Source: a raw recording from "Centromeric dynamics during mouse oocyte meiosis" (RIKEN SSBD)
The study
A collection of confocal time-lapses of mouse oocytes in meiosis, on SUMO, PIAS ligases, Sgo2 and PP2A at centromeres, and on centromeric cohesion.

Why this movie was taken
It is one of several recordings of oocytes expressing dominant-negative PIAS tethered to kinetochores, through a Rec8 fragment that is by its name either non-cleavable (nc) or cleavable. This oocyte has the non-cleavable version, mNeonGreen-PIAS(dn)-Rec8f(nc)-CENP-C; "mut" in the file name presumably refers to it. Left panel: green is mNeonGreen on the fusion, magenta is H2B-mCherry (chromosomes), as a maximum projection of 10 planes 2.6 µm apart, so depth is lost. Right panel: transmitted light, middle plane only. 0.119 µm per pixel; field 30 µm. 161 frames, about 5.86 min apart, 0 to 937.1 min; the stage at the first frame is not recorded. 17 frames are missing and black. Whole-field jumps are probably the microscope re-centring. Images are smoothed, gamma 0.8, with fixed contrast per channel; a weak channel can show mostly background, and bleaching is uncorrected. The movie was not chosen for its content and may be uneventful.

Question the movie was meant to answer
In an oocyte carrying the non-cleavable fusion, how do the chromosomes and the green signal behave over time, and does either change in arrangement, position or brightness?

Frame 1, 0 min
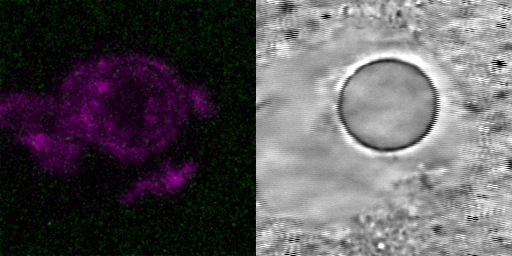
This is a mouse oocyte still arrested in prophase I, with its nucleus (the germinal vesicle) intact. The large smooth sphere, about 11 µm across, is its nucleolus, sitting in clear nucleoplasm against granular cytoplasm. H2B-mCherry shows decondensed chromatin wrapped around the nucleolus as a shell, with clumps and strands reaching away from it. This resembles the "surrounded nucleolus" arrangement, known from other work to mark fully grown, transcriptionally quiet oocytes competent to resume meiosis.

On resumption, the nuclear envelope breaks down, chromosomes condense into bivalents and a spindle aligns them. At anaphase I, separase cleaves Rec8 cohesin on chromosome arms, while Sgo2-PP2A protects centromeric Rec8 so that sister chromatids stay paired until meiosis II. The fusion uses CENP-C to bring dominant-negative PIAS, meant to block SUMO ligase activity, to kinetochores. Separase should cut a cleavable Rec8 linker and release PIAS(dn) with its mNeonGreen; the non-cleavable linker should hold both there through anaphase. The test is whether chromosomes still align and separate, and whether the tag persists.

For now, mNeonGreen shows only scattered specks, inside and outside the chromatin alike, with no convincing centromeric foci. The fusion may be scarce, not yet translated or below detection.

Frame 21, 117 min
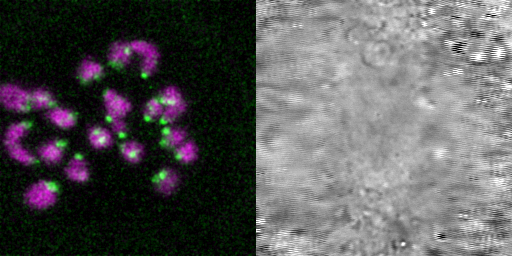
The oocyte has resumed meiosis and reached prometaphase I. Between 23 and 35 min the germinal vesicle breaks down: the clear nucleus loses its boundary, the nucleolus disperses, and chromatin collapses into a cluster. Cdk1 activation probably drives this. H2B-mCherry then brightens as condensin-driven compaction packs more histone into less volume, turning thick, tangled masses at 59 min into compact, mostly separate bodies by 117 min, some curved as bivalents can be.

The fusion loads onto kinetochores as the envelope goes. mNeonGreen foci are absent at 23 min, present at 35 min and near their brightest at 53 to 59 min, then slightly dimmer by 117 min. They come to sit mostly at chromosome tips, often paired, as expected for mouse telocentric centromeres. Rapid loading at breakdown suggests that fusion already in the cytoplasm gains access to the centromeres; new translation or stronger CENP-C binding in M phase could also contribute.

The bivalents have spread apart without forming a plate. In other mouse oocytes, growing microtubules push them outward at this stage; the spindle is unlabelled here. It is too early to call this a PIAS(dn) alignment defect.

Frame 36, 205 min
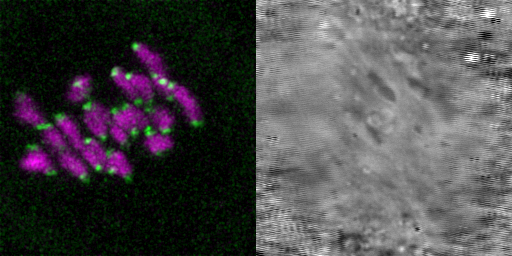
The oocyte is in mid-to-late prometaphase I, and its bivalents are coming under tension along one common axis, so a bipolar spindle has probably formed. At 129 min one bivalent is already drawn into a thin rod with mNeonGreen foci at both ends, while most remain compact and variously oriented. By 164 min many lie parallel as elongated rods, and by 205 min most sit in a loose band across that shared axis. Homologous kinetochores are probably being pulled toward opposite poles while chiasmata, held by arm cohesin, resist; no homologs have visibly separated.

The band is still staggered, with some bivalents nearly end to end. One chromosome well outside the group at 164 min is no longer isolated by 176 min, so it may have congressed. About three hours after envelope breakdown, this is not clearly a delay for a mouse oocyte. Foci persist at chromosome ends without clear loss, so the kinetochore-tethered fusion has not prevented bivalents from stretching and orienting.

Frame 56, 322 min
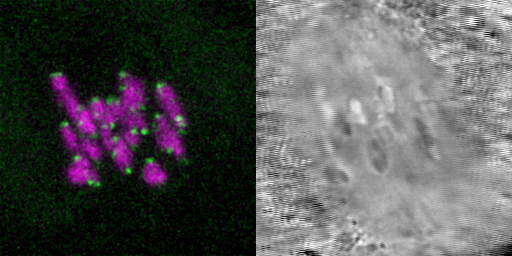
The oocyte is still in late prometaphase I: its bivalents have become more uniformly bi-oriented, but they have not settled on one equator. By 264 to 281 min most are parallel rods with mNeonGreen foci at opposite ends, so spindle forces are probably stretching homologs against arm cohesion. Their shared axis then turns gradually, which suggests that the spindle or the whole oocyte is rotating.

Congression is not steady. The compact chromosome lying off the band at 211 and 223 min is no longer isolated by 228 min, a quick move of some microns if it has congressed. From 299 min another stands free at the opposite, poleward edge and stays there at 322 min, its visible foci facing the group. It may have lost a stable attachment during error correction, though it could be a univalent or a bivalent seen nearly end-on.

Roughly five hours after envelope breakdown, a plate this staggered hints at poor alignment, but only controls could tie that to PIAS(dn). No anaphase is visible. The fusion remains at kinetochores, but its foci lose roughly a quarter of their brightness while H2B-mCherry does not fall. Bleaching or slow turnover of the fusion therefore explains the loss better than depth.

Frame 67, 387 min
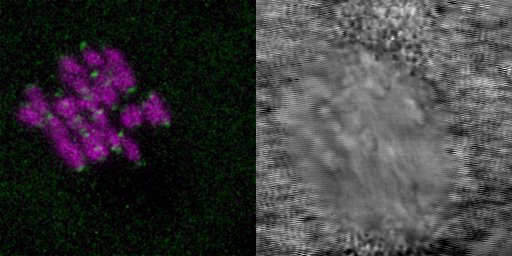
The oocyte remains in meiosis I with its homologs still paired, while the whole spindle probably tips toward the viewing axis and back. From 334 to 363 min the rods shorten together and spread apart. By 375 min they appear as about 20 compact bodies, most in a ring around a few inner ones, with mNeonGreen foci largely over the bodies rather than at opposite ends. This fits bivalents seen end-on around a spindle; tension loss would not easily explain the coordinated rearrangement or the return of parallel rods by 387 min.

Mouse oocytes have 20 bivalents, so the count supports intact pairing and makes the earlier univalent idea less likely. It also means tilt may have exaggerated the stagger I described. At 387 min faint parallel streaks cross the granule-poor zone, probably spindle fibres.

No separated homolog sets are visible. The fusion remains at kinetochores, but its foci keep fading through 369 min while H2B-mCherry does not; only the further drop at 387 min is shared by both markers and could reflect depth or focus.

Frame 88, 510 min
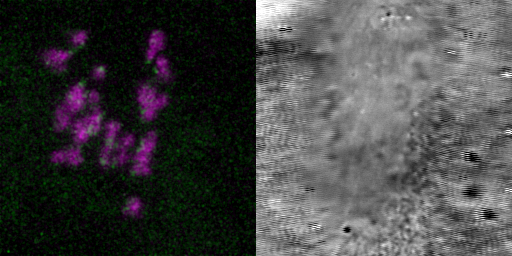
The oocyte divides: it completes anaphase I, pinches off a polar body and goes straight into meiosis II. At 392 min the bivalents still form one group. By 398 min two chromosome sets lie at least 24 µm apart, with the spindle's clear zone running between them through a constriction, and by 404 min a sharply curved boundary, fitting a polar body about 20 µm across, has closed between them. In the set in full view, mNeonGreen foci sit mostly at the ends facing away from the other set, where kinetochores drawn poleward would lead. Arm cohesion has therefore been released, presumably by separase, despite PIAS(dn) at kinetochores.

The retained set gathers into a ring about 10 µm across by 422 min, with brighter H2B-mCherry and foci that stay clear to 474 min. It loosens from 480 min, and by 510 min chromosomes are scattered over about 20 µm without a plate. This fits prometaphase II: in other mouse oocytes chromosomes individualise about 80 min after anaphase I onset and then lie up to 15 µm from the centre (PMC6680117). Scattering alone therefore does not show lost centromeric cohesion.

The fusion survived separase activity. Its foci lose nearly half their brightness by 492 min, but well over an hour after anaphase, as the cluster spreads and H2B-mCherry dims slightly; this need not mean release.

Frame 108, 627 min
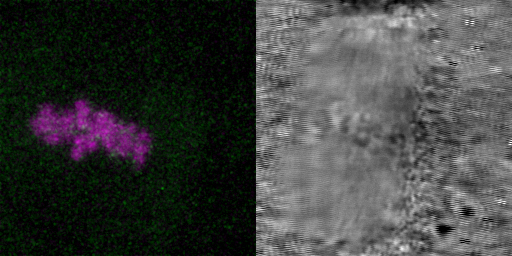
The oocyte has reached metaphase II, its chromosomes gathered on one equator. The scattered chromosomes form a broken band by 527 min; two stragglers still lie on opposite sides at 551 min, one body still stands off the band at 580 min, and by 586 min none is separate. A plate about 14 to 16 µm long then persists through 609 and 627 min, uneven at its edges. Faint fibres in the granule-poor zones on both sides fit a bipolar spindle crossing it. The first 17 minutes look too abrupt for congression alone, so the spindle may also have turned side-on.

The plate argues against widespread loss of centromeric cohesion: single chromatids cannot bi-orient normally and would not be expected to hold such a plate. One or two separated pairs could still hide within it.

The mNeonGreen foci fade further by 527 min, to under half their strength in the compact ring, then hold at that level while H2B-mCherry stays clear, so depth alone is a less convincing explanation. They remain weak but above background. Bleaching or turnover of the fusion could contribute; separase cleavage is not expected here.

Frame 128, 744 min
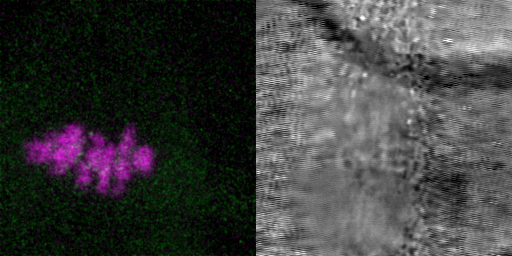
The oocyte holds metaphase II without entering anaphase, as an unfertilised mouse egg should. The chromosomes stay in a band about 15 µm long, and fibres still run through the clear zones on both sides. The plate remains ragged: a body at its end at 668 min and a small one off its edge at 726 min are no longer separate by the following frames, so attachments may still be adjusting. In other mouse eggs, chromosomes hold steady positions once metaphase II is reached (PMC6680117), so continued raggedness is worth watching.

The dark boundary facing one spindle pole is probably where the oocyte meets its first polar body. It lies roughly 15 µm from the plate at 627 min, 12 µm at 668 min, 7 µm at 726 min and 11 µm at 744 min. The closest approach coincides with a broader plate, so the spindle is probably tilting or the whole egg turning rather than the spindle migrating steadily.

mNeonGreen remains as faint specks on the chromosomes even when H2B-mCherry brightens at 726 min, so focus alone is an unlikely cause of its weakness.

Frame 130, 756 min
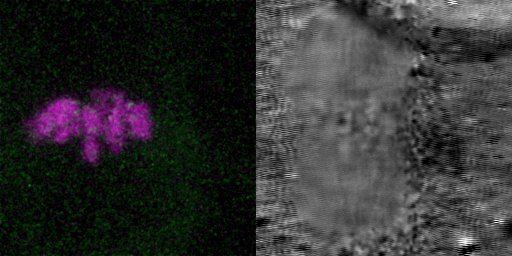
The oocyte is still in metaphase II, with chromosomes held at the middle of a bipolar spindle but not settled on a tight equator. They draw into a more even band at 750 min. By 756 min one body juts about 2.5 µm toward the pole away from the boundary, while fainter chromatin bulges on the opposite side. Similar projections were present at 744 min, so attachment adjustment or slight tilt explains this better than anaphase; no two sets have separated.

The spindle is now clearest as a granule-free barrel about 25 µm long, one end against the boundary and the plate near its middle. Plate and boundary stay about 12 µm apart, so the spindle is not visibly migrating. Mouse metaphase II spindles are normally held parallel to the cortex (PMC8448345), so a pole pointing at the probable polar body is unusual. The spindle may not have settled parallel after anaphase I, or this single plane may misrepresent how the curved surface lies around it.

Faint mNeonGreen specks persist on the chromosomes, so some fusion probably remains tethered.

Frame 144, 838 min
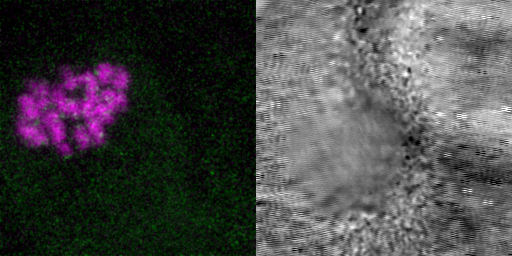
The oocyte still holds metaphase II, but small chromosomes begin to leave its plate and return. None stands free at 785 min. At 791 and 797 min two bodies about 2 µm across lie 7 to 8 µm to either side of the plate, along the spindle axis, while the rest stay put. The body on the far side from the boundary is no longer isolated by 802 min and the other by 814 min. At 820 min a body again stands about 6 µm off on the far side, rejoining by 826 min.

Sister chromatids from one pair that has lost centromeric cohesion are a reasonable explanation: each body carries roughly a quarter to a half of the H2B-mCherry of an average chromosome in the plate, though depth could lower that. In eggs with partly degraded Rec8, freed chromatids likewise scatter and often realign (PMC9858517). Intact pairs losing bi-orientation remain possible. An mNeonGreen speck on the poleward side of one body at 808 min is where a pulling kinetochore would be.

The plate alternately broadens, as at 779 and 838 min, and narrows, while the spindle's clear zone looks shorter at 838 min. That suggests tilting rather than segregation. mNeonGreen specks remain faint but present.

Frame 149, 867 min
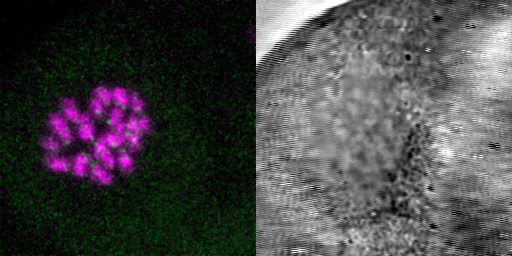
The oocyte is still held in metaphase II, and its plate is turning face-on as the spindle tips toward the viewing axis. Between 843 and 867 min the band opens into a rounded cluster with a hollow centre, containing roughly 20 compact bodies. One small body stands about 7 µm off at 843 min, again on the side away from the boundary, but has rejoined by 849 to 855 min, so it probably congressed, although the tilt could also have hidden it. Repeated excursions on the same side suggest that the same unstable chromosome or chromatid is involved. A count near 20 fits 20 sister pairs and argues against widespread separation into single chromatids.

From 849 min a separate H2B-mCherry mass enters the field across the dark boundary, probably brought in by re-centring. It is most likely first polar body chromatin, which fits the two-way division seen earlier and identifies the boundary as the face between egg and polar body.

Faint mNeonGreen specks remain among the chromosomes, so some fusion has persisted hours beyond anaphase I, as a non-cleavable linker would allow.

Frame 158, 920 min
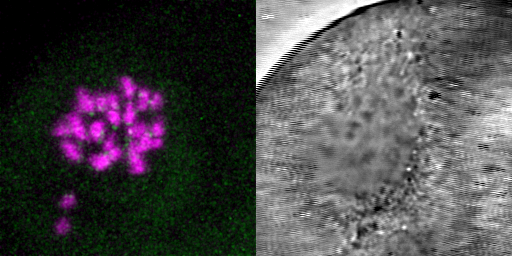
The oocyte is still held in metaphase II, but it is losing chromosomes from the plate. One small body stands 7 µm from the cluster's centre at 873 min and has rejoined by 879 min. At 890 min one is out again at about 8 µm, and by 902 to 908 min it lies 11 to 12 µm away. A second follows on the same side by 914 min. At 920 min they lie about 10 and 13 µm out, some 3 µm apart, near or beyond the edge of the granule-free spindle zone.

Unlike earlier strays, neither has returned. Each carries only about a third to nearly half of the H2B-mCherry of an average plate body, so they could well be sister chromatids from one pair whose centromeric cohesion failed; two chromosomes that lost bi-orientation are the alternative. The plate keeps its rounded outline throughout, so spindle tilt does not readily explain the departures. The rest remain a clustered, uneven plate, so this is not anaphase. In other mouse eggs, metaphase II chromosomes keep stable positions (PMC6680117), which makes these losses unusual.

Faint mNeonGreen specks persist in the cluster, so the fusion's presence has not prevented this loss; whether PIAS(dn) causes it needs controls.

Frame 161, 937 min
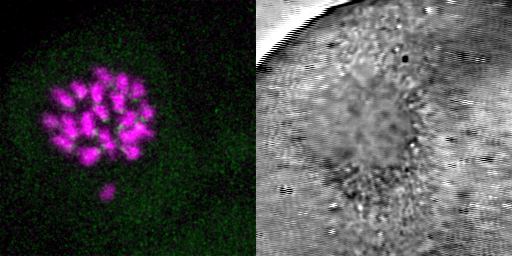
The oocyte ends the movie still in metaphase II, its plate intact and seen nearly face-on as a rounded array of roughly 20 compact bodies. A metaphase II hold is not itself a defect: unfertilised mouse eggs normally wait there, with Emi2 inhibiting the APC/C.

The two strays now lie nearer the plate, about 10 to 11 µm from its centre at 925 min and 9 to 10 µm at 931 min. By 937 min only one is seen. The other may have left the imaged depth or overlapped another chromosome; nothing shows it rejoining the plate. The plate's outline does not change as they come in, so they are probably moving on the spindle rather than merely swinging with it, as misaligned chromatids do when they are carried back toward the equator in other mouse eggs (PMC9858517). Motion in depth remains possible.

Weak mNeonGreen foci sit at one end of several chromosomes, as telocentric centromeres would, so the fusion remains tethered, at roughly a quarter of its early prometaphase I brightness.

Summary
This mouse oocyte resumes meiosis, divides once and holds in metaphase II. Its nuclear envelope breaks down between 23 and 35 min, and mNeonGreen foci appear at the same time, brightest near 53 to 59 min, at chromosome ends where mouse kinetochores lie. Bivalents condense by 117 min and are stretched into parallel rods by 205 to 322 min, probably against arm cohesion, but remain staggered. At 375 min about 20 bodies show that homologs are still paired.

Anaphase I falls between 392 and 398 min, about six hours after envelope breakdown: two chromosome sets lie at least 24 µm apart across a constriction, which has closed into a polar body boundary by 404 min. The retained set clusters by 422 min, scatters by 498 to 510 min as in normal prometaphase II (PMC6680117), and forms a plate by 586 min that holds to the end. Small bodies leave this plate from 791 min.

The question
The movie answers most of it. The fusion loads onto kinetochores, and bivalents still orient, separate and yield a polar body. The foci fade gradually through meiosis I, are clear in the retained set at 422 to 474 min, drop by nearly half at 492 min and stay weak but present to 937 min. Persistence fits a non-cleavable linker, but a cleavable-linker oocyte from the same day also shows foci after its division, so visibility alone does not prove it. Chromosome arrangement changes most in metaphase II, where small bodies stray at 791 to 797, 808, 820, 843, 873 and 890 to 937 min. Whether each homolog pair separated correctly cannot be told.

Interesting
1. Small chromosomes leave an otherwise stable plate, at first returning, later staying out. Their low H2B-mCherry suggests single chromatids, and freed chromatids behave this way after partial Rec8 loss (PMC9858517). Two other non-cleavable oocytes also show strays in meiosis II, one with up to seven at once; the single cleavable-linker oocyte compared at that stage shows almost none. This hints that PIAS(dn) held at kinetochores after anaphase I weakens centromeric cohesion, but the sample is tiny and linker controls without PIAS(dn) are missing. Confidence is high for the departures, moderate for chromatids, low for the cause. Chromosome spreads with centromere counts would test it.

2. mNeonGreen fades from early prometaphase I onward while H2B-mCherry does not. A cleavable-linker oocyte that stayed in meiosis I fades too, so separase is not needed; bleaching, turnover or reduced CENP-C binding are likelier. Unexposed oocytes would separate these.

3. One spindle end abuts the probable polar body boundary at 756 min, although metaphase II spindles usually lie parallel to the cortex (PMC8448345). Incomplete settling after anaphase I or a single-plane view could explain it. Confidence is low; labelled microtubules and membrane would show the orientation.

